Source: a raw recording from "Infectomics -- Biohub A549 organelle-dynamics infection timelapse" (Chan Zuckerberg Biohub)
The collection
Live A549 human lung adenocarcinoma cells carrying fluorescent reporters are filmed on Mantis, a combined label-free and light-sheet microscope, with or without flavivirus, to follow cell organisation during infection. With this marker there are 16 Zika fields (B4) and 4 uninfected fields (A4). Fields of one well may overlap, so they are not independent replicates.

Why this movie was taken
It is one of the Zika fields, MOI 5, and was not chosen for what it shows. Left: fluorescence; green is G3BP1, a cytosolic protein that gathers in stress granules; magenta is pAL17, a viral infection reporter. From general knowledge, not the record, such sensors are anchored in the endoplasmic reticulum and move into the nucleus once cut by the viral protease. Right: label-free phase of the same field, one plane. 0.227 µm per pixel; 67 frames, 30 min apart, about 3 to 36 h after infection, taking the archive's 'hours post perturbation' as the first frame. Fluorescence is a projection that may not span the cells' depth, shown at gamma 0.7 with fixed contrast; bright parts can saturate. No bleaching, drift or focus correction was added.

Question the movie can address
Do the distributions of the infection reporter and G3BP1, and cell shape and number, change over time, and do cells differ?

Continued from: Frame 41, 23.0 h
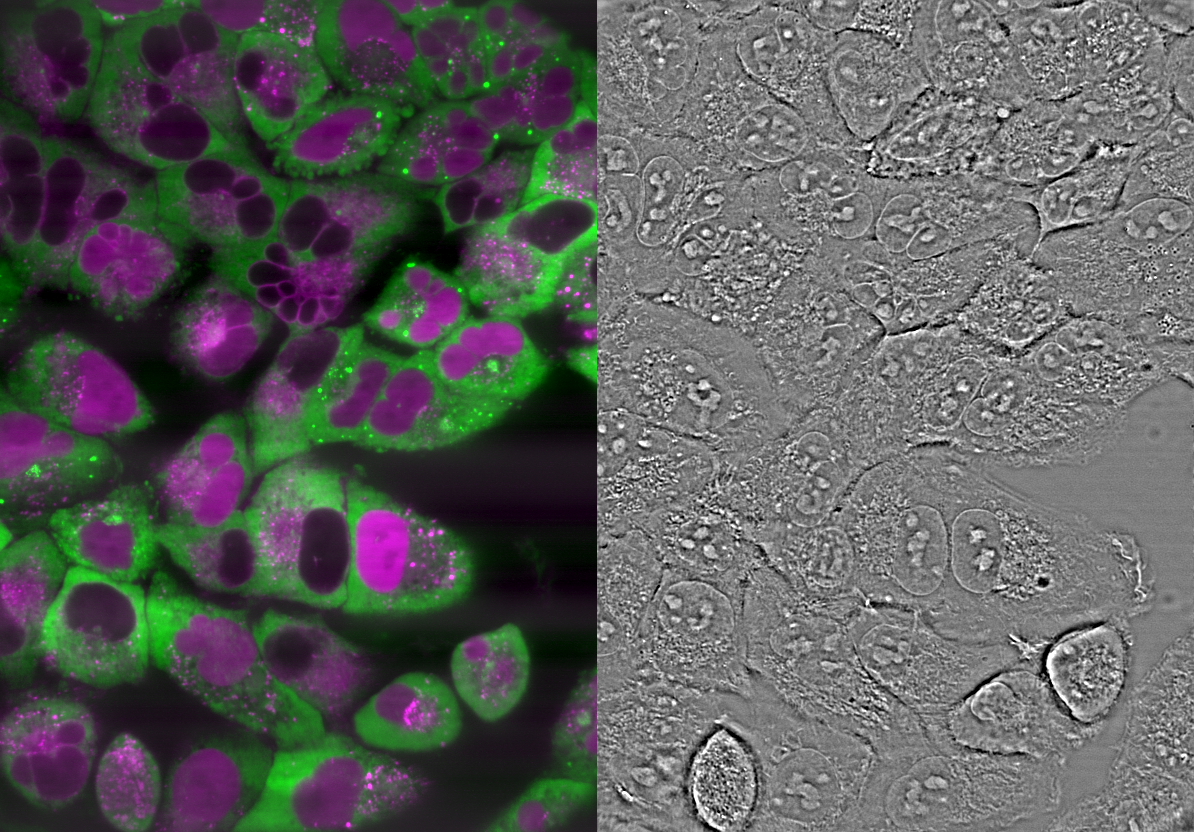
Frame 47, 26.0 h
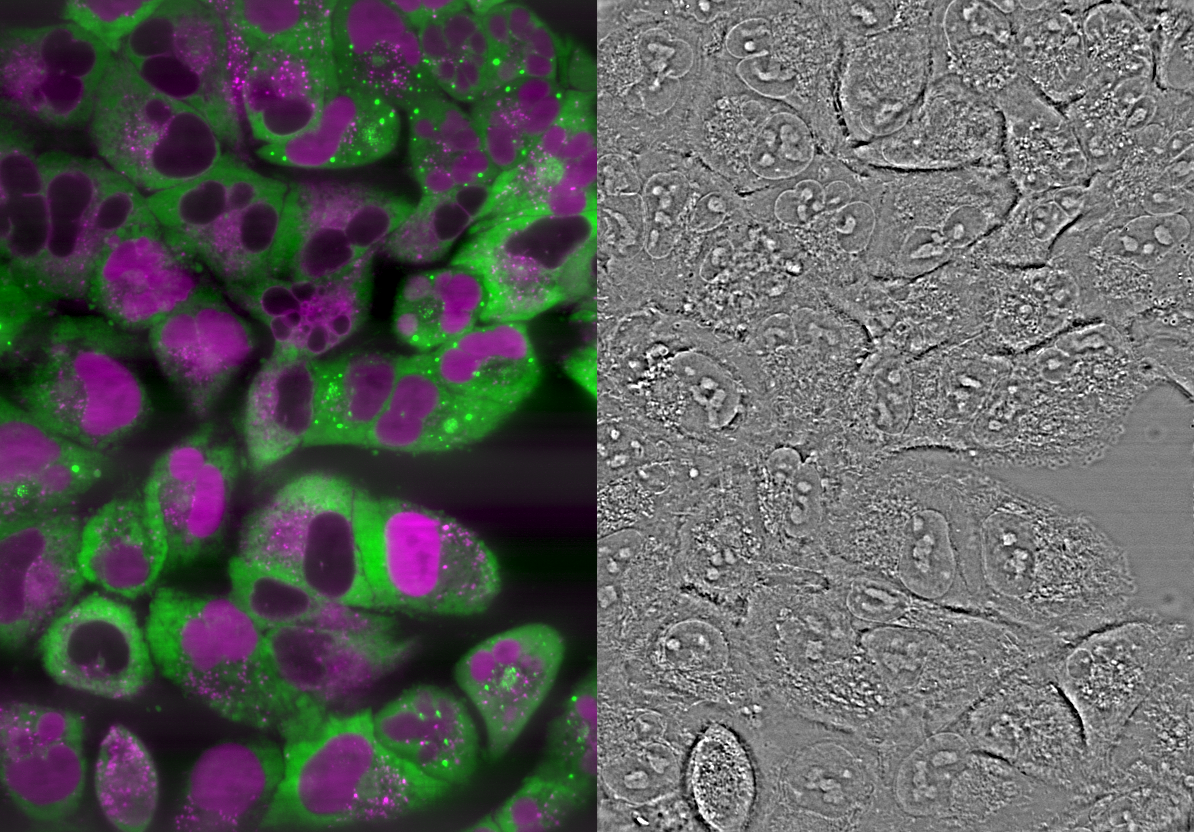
The infection-associated states are now stable or advancing slowly. In the open-edge pair one nucleus stays filled with reporter and the other dark, so neighbours can differ for many hours. Both daughters of the isolated cell flatten from 24.5 h with reporter in lobed nuclei. G3BP1 puncta are already clear in one of them at 24.0 h, some two hours after division and soon after its nucleus refilled, and both carry them by 25.5 h. The high-G3BP1 daughters beside the open area keep theirs in every frame, as does the undivided pair next to them, making stress granules likelier than passing blebs, though stable aggregates remain possible. Yet the brightest reporter nucleus sits in a cell with smooth G3BP1, so release does not predict granules, and my infection-linked reading remains only an association.

The upper-edge blebbing cell re-spreads smoothly, with reporter in its nucleus and G3BP1 puncta, so that blebbing was not death. The left-side cell gains refractile bodies around its reporter-filled nucleus from 25.0 h, perhaps vacuoles or early stress. At the lower-left corner, lobed nuclei appear to gain reporter, tentatively new cleavage. I see no clear division.

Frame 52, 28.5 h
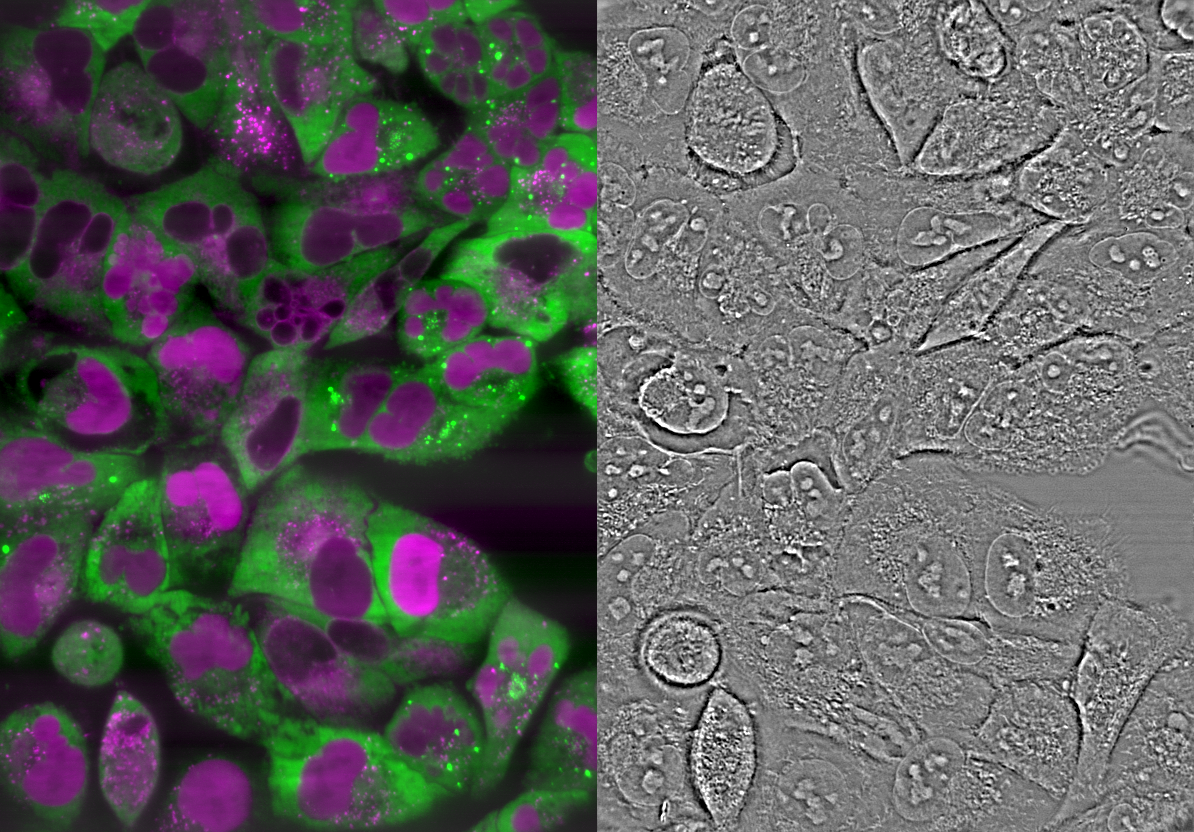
Reporter release now seems to reach the open-edge cell whose nucleus had stayed dark beside its bright partner. Its nuclear signal rises gradually from about 27.0 h and by 28.5 h is about twice that of its cytoplasm, while a small nucleus just below stays dark, so delayed protease cleavage is likelier than a general brightening.

Two reporter-negative cells enter mitosis. The lower-left one loses its nuclear boundary by 27.0 h and shows a plate excluding G3BP1 at 27.5 h, but is still one shrunken sphere at 28.5 h. That is slower than earlier divisions, although a tilted spindle could hide separation. The upper-left one rounds by 28.5 h, with G3BP1 entering its centre. A reporter-positive cell at the upper edge loses its nuclear rim at 28.0 h and is a rounded, blebbing body by 28.5 h, reporter and G3BP1 mixed; this is probably mitosis too, though injury is possible.

In the left-side reporter-positive cell a G3BP1-free space opens beside the already indented nucleus. Zika can cause ER-derived vacuoles in other cells, but retraction or cell overlap could look similar.

G3BP1 puncta persist and cluster beside the nuclei of the undivided high-G3BP1 pair. The blebbing upper-edge cell repeatedly rounds and re-spreads, keeping its nuclear reporter.

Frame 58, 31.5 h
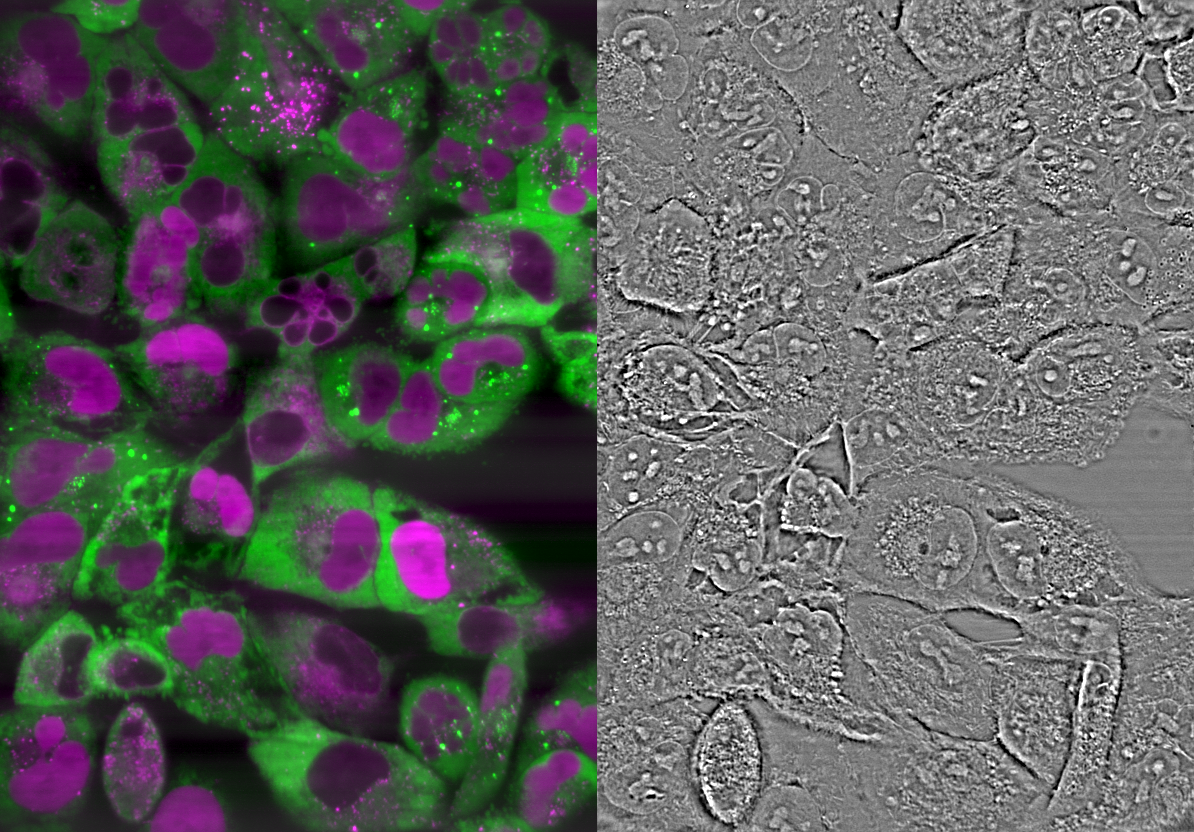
Both reporter-negative mitoses finish, so division still occurs as late as about 29 h. The lower-left sphere becomes two bodies by 29.0 h. From 29.5 h its daughters spread with nuclei that still largely exclude reporter, so its mitosis was slow rather than failed. The upper-left cell divides too, leaving neighbours with strongly lobed, dark nuclei. By 31.5 h another left-side cell shows a plate-like G3BP1-free zone with G3BP1 around it, probably metaphase. Where the reporter-positive cell rounded at the upper edge, a flat cell with a reporter-filled nucleus and nucleoli is present by 31.5 h, favouring mitosis over injury, though the cells are partly out of view.

The left-side reporter-positive cell closes its G3BP1-free space and re-flattens, so that change was not lasting damage. Two reporter-positive neighbours below it now look stressed: one retracts around a shrinking nucleus, while G3BP1 in the other, a daughter of the 5 h division, turns lacy around clear spaces from about 30 h. Vacuoles or retraction could explain this.

The open-edge partner keeps its newly gained nuclear reporter, while small clear spaces appear beside its bright neighbour's nucleus from 31.0 h. Near the lower edge, a nucleus loses reporter by 31.5 h, perhaps approaching mitosis, though G3BP1 remains excluded. G3BP1 puncta persist in the high-G3BP1 cells beside the open area.

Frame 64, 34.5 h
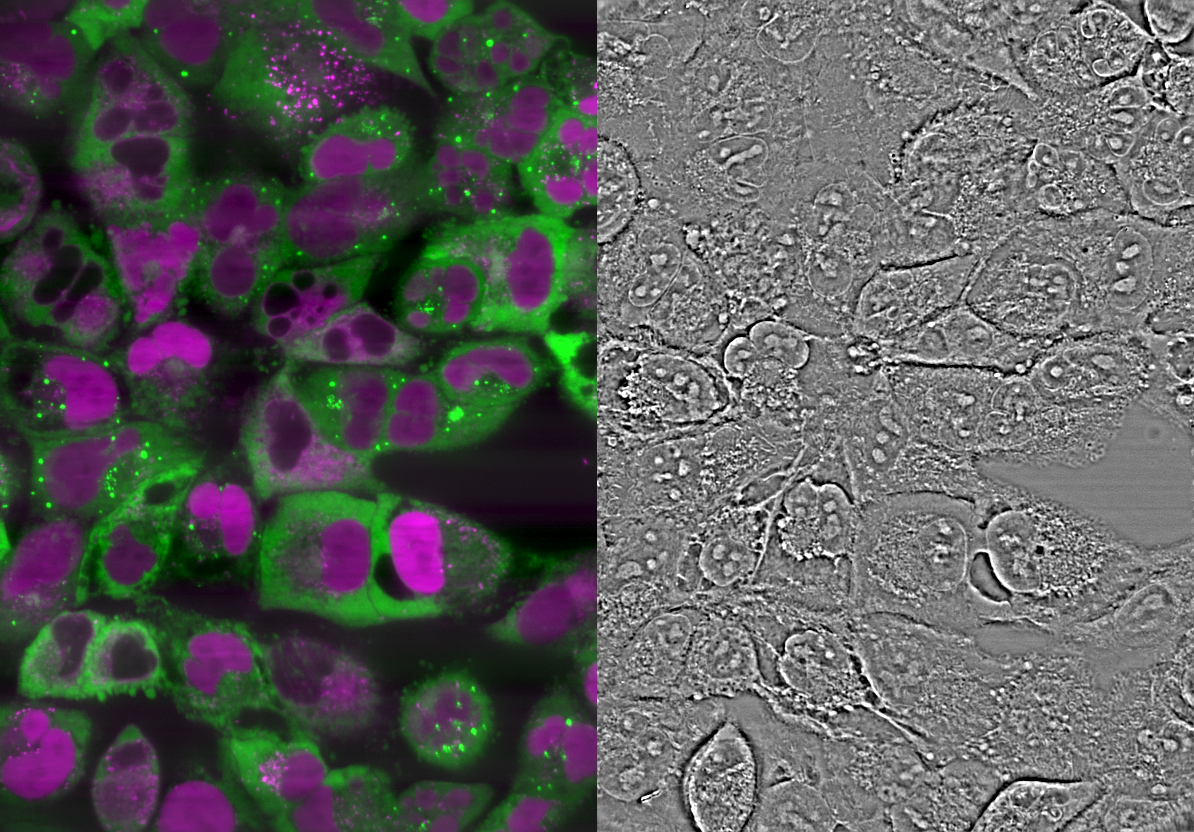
The lower-edge cell that lost its nuclear reporter at 31.5 h was indeed approaching mitosis. G3BP1 enters its centre as it rounds at 32.0 h. It blebs around 33.0 h, and by 33.5 h two daughters lie side by side with re-formed nuclei. By 34.5 h reporter fills both nuclei again, one beside bright puncta. This is a second reporter-positive division and supports dispersal and re-import of freed reporter. The left-side metaphase cell also exits mitosis, leaving lobed nuclei that exclude reporter.

The brightest open-edge cell develops damage-like remodelling. The clear spaces beside its nucleus enlarge from 32.0 h, and by 33.5 h the lower one dominates as a smooth crescent lacking G3BP1 and reporter. It lies on that cell's own side of the boundary with its partner, with cytoplasm above and below it, so a vacuole is likelier than a gap between the two. Zika-infected cells are known to vacuolate heavily (PMC7508361), but a local thinning of the cytoplasm could look the same. G3BP1 there stays smooth.

The lacy neighbour still has clear spaces and has not died. A formerly dark nucleus near the right edge gains reporter, probably later cleavage, while G3BP1 puncta become clearer in the left-side reporter-positive cell.

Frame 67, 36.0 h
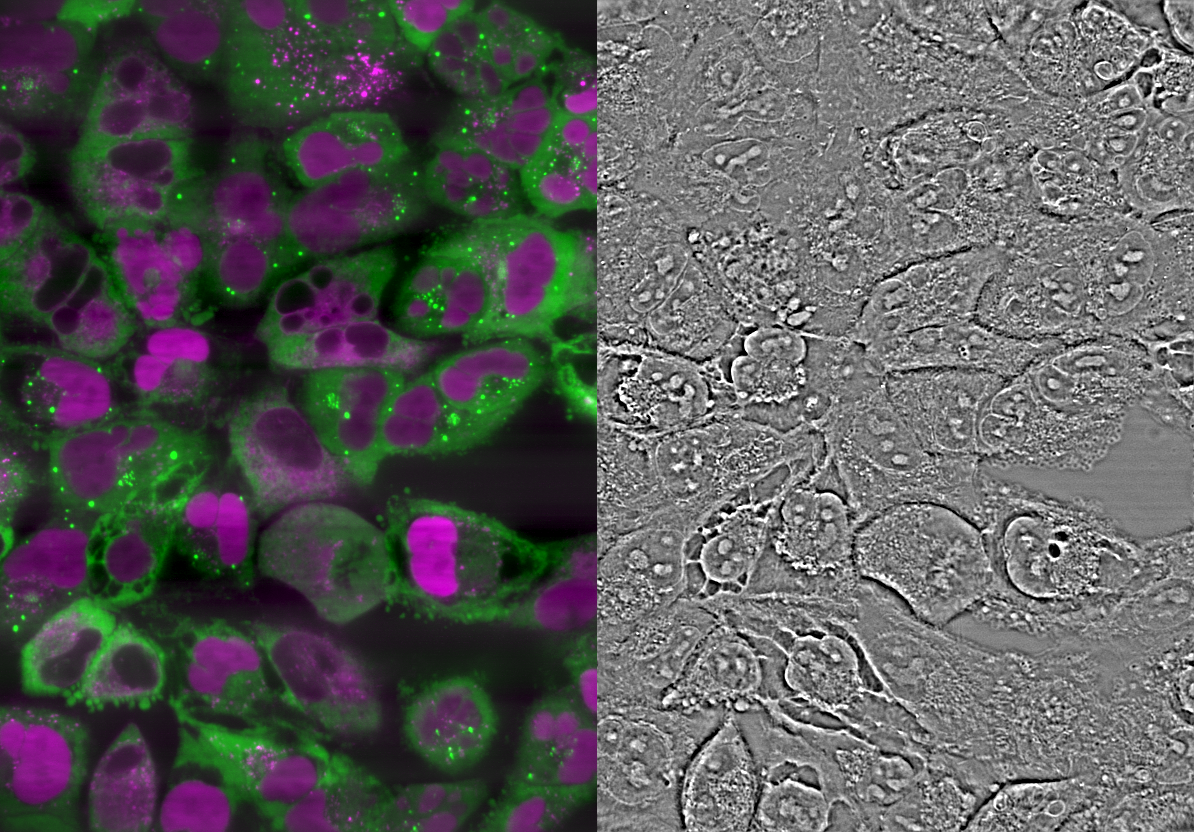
The recently reporter-positive open-edge partner probably enters mitosis as the movie ends. Its nucleus is still intact but more central at 35.0 h. By 35.5 h reporter and G3BP1 mix across a rounded cell and phase shows no nuclear rim. An irregular G3BP1-poor zone at 36.0 h may be chromosomes, but no division is seen. Diffuse G3BP1 also dims, perhaps through dilution into nuclear space or rounding beyond the imaged depth; injury is less likely but possible.

The crescent in its bright neighbour has already collapsed to thin clefts at 35.0 h, before the partner rounds, so that rounding did not close it. Another clear space opens at the cell's outer end by 35.5 h, which keeps reversible vacuoles likelier than a gap between the partners. The neighbour keeps its filled nucleus but gains G3BP1-rich marginal blebs.

The lacy cell gains many clear spaces around a rounder nucleus, separated by G3BP1 strands. This suggests renewed vacuolation, possibly infection-related. At left, lobed nuclei that were dark at 28.5 h now hold reporter, and G3BP1 puncta have appeared around them. Puncta persist in several other reporter-positive cells, while some lobed nuclei still exclude reporter, so cells remain divergent at 36 h.

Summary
Zika translates its RNA at the ER and makes a protease there. If pAL17 works like similar sensors, cleavage frees its signal to enter the nucleus. At 3–10 h reporter is mainly perinuclear and G3BP1 diffuse, while the A549 cells migrate, bleb reversibly and divide. One open-edge nucleus fills from about 10–12 h and by 15.5 h holds twice the reporter of its own cytoplasm. A second follows by 15.5 h and many more from 16.5 h, so protease activity probably becomes detectable cell by cell, though some nuclei still exclude reporter at 36 h. G3BP1 puncta appear from about 17 h and persist in several reporter-positive cells, probably as stress granules. Divisions finish throughout, including in reporter-positive cells by 22 h and 33.5 h, and the sheet becomes more crowded. Two abnormal-looking cells die, at about 9–10.5 h and 12.5–14 h, before widespread reporter release. Late stress stays local: one cell turns lacy from about 30 h, clear spaces come and go in the brightest open-edge cell from 31 h, and its partner rounds at 35.5–36 h, probably for mitosis.

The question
Yes for distributions, partly for number. Reporter moves from perinuclear cytoplasm (3 and 9 h) into one clearly bright nucleus (13–15.5 h), then many (23 and 36 h). G3BP1 changes from smooth to punctate in some cells (23 and 36 h). Cells clearly differ: at 23 h the open-edge pair has one filled and one dark nucleus. Shape changes through migration, blebbing, division and late vacuole-like remodelling. Division raises cell number locally, but migration across the field edge prevents a reliable count of net growth. Two uninfected fields (one well) put this in context: most nuclei there stay dimmer than their cytoplasm to 36 h and G3BP1 puncta do not build up, while a second Zika field shows both changes. Nuclear filling and puncta are therefore probably infection effects; lobed nuclei, reporter streaks, blebbing and division occur without virus. There is no independent viral marker, and projection can blur nuclear and cytoplasmic signal.

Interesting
1. The open-edge neighbours gain nuclear reporter about 15 h apart (about 12 and 27 h). They may differ in viral entry, replication or antiviral state, or the second may be infected later. The delay is clear, its cause unknown. Track many pairs, stain for NS3 and viral RNA, and compare protease-dead virus or an uncleavable sensor.

2. Nuclei lobe around reporter clusters. Some lobes exist at 3 h, others form at mitotic exit (12–15.5 h), and uninfected cells have them too, so infection is not needed; trapped ER may shape re-forming envelopes. I am confident of the lobing, not of the mechanism. Film DNA, lamin and ER in uninfected cells with and without pAL17.

3. G3BP1 puncta last many hours in the high-G3BP1 cells beside the open area, yet the brightest reporter nucleus sits in a cell with smooth G3BP1. In Zika-infected A549 cells, PKR-dependent eIF2α phosphorylation comes after 12 h and peaks at 24 h (PMC10653888), which fits the timing, and only some infected cells form granules in other work (PMC6613768). Granules may depend on G3BP1 level or infection stage. The mismatch is clear, granule identity only probable. Test for poly(A) RNA and eIF3, cycloheximide dissolution, and dependence on PKR.

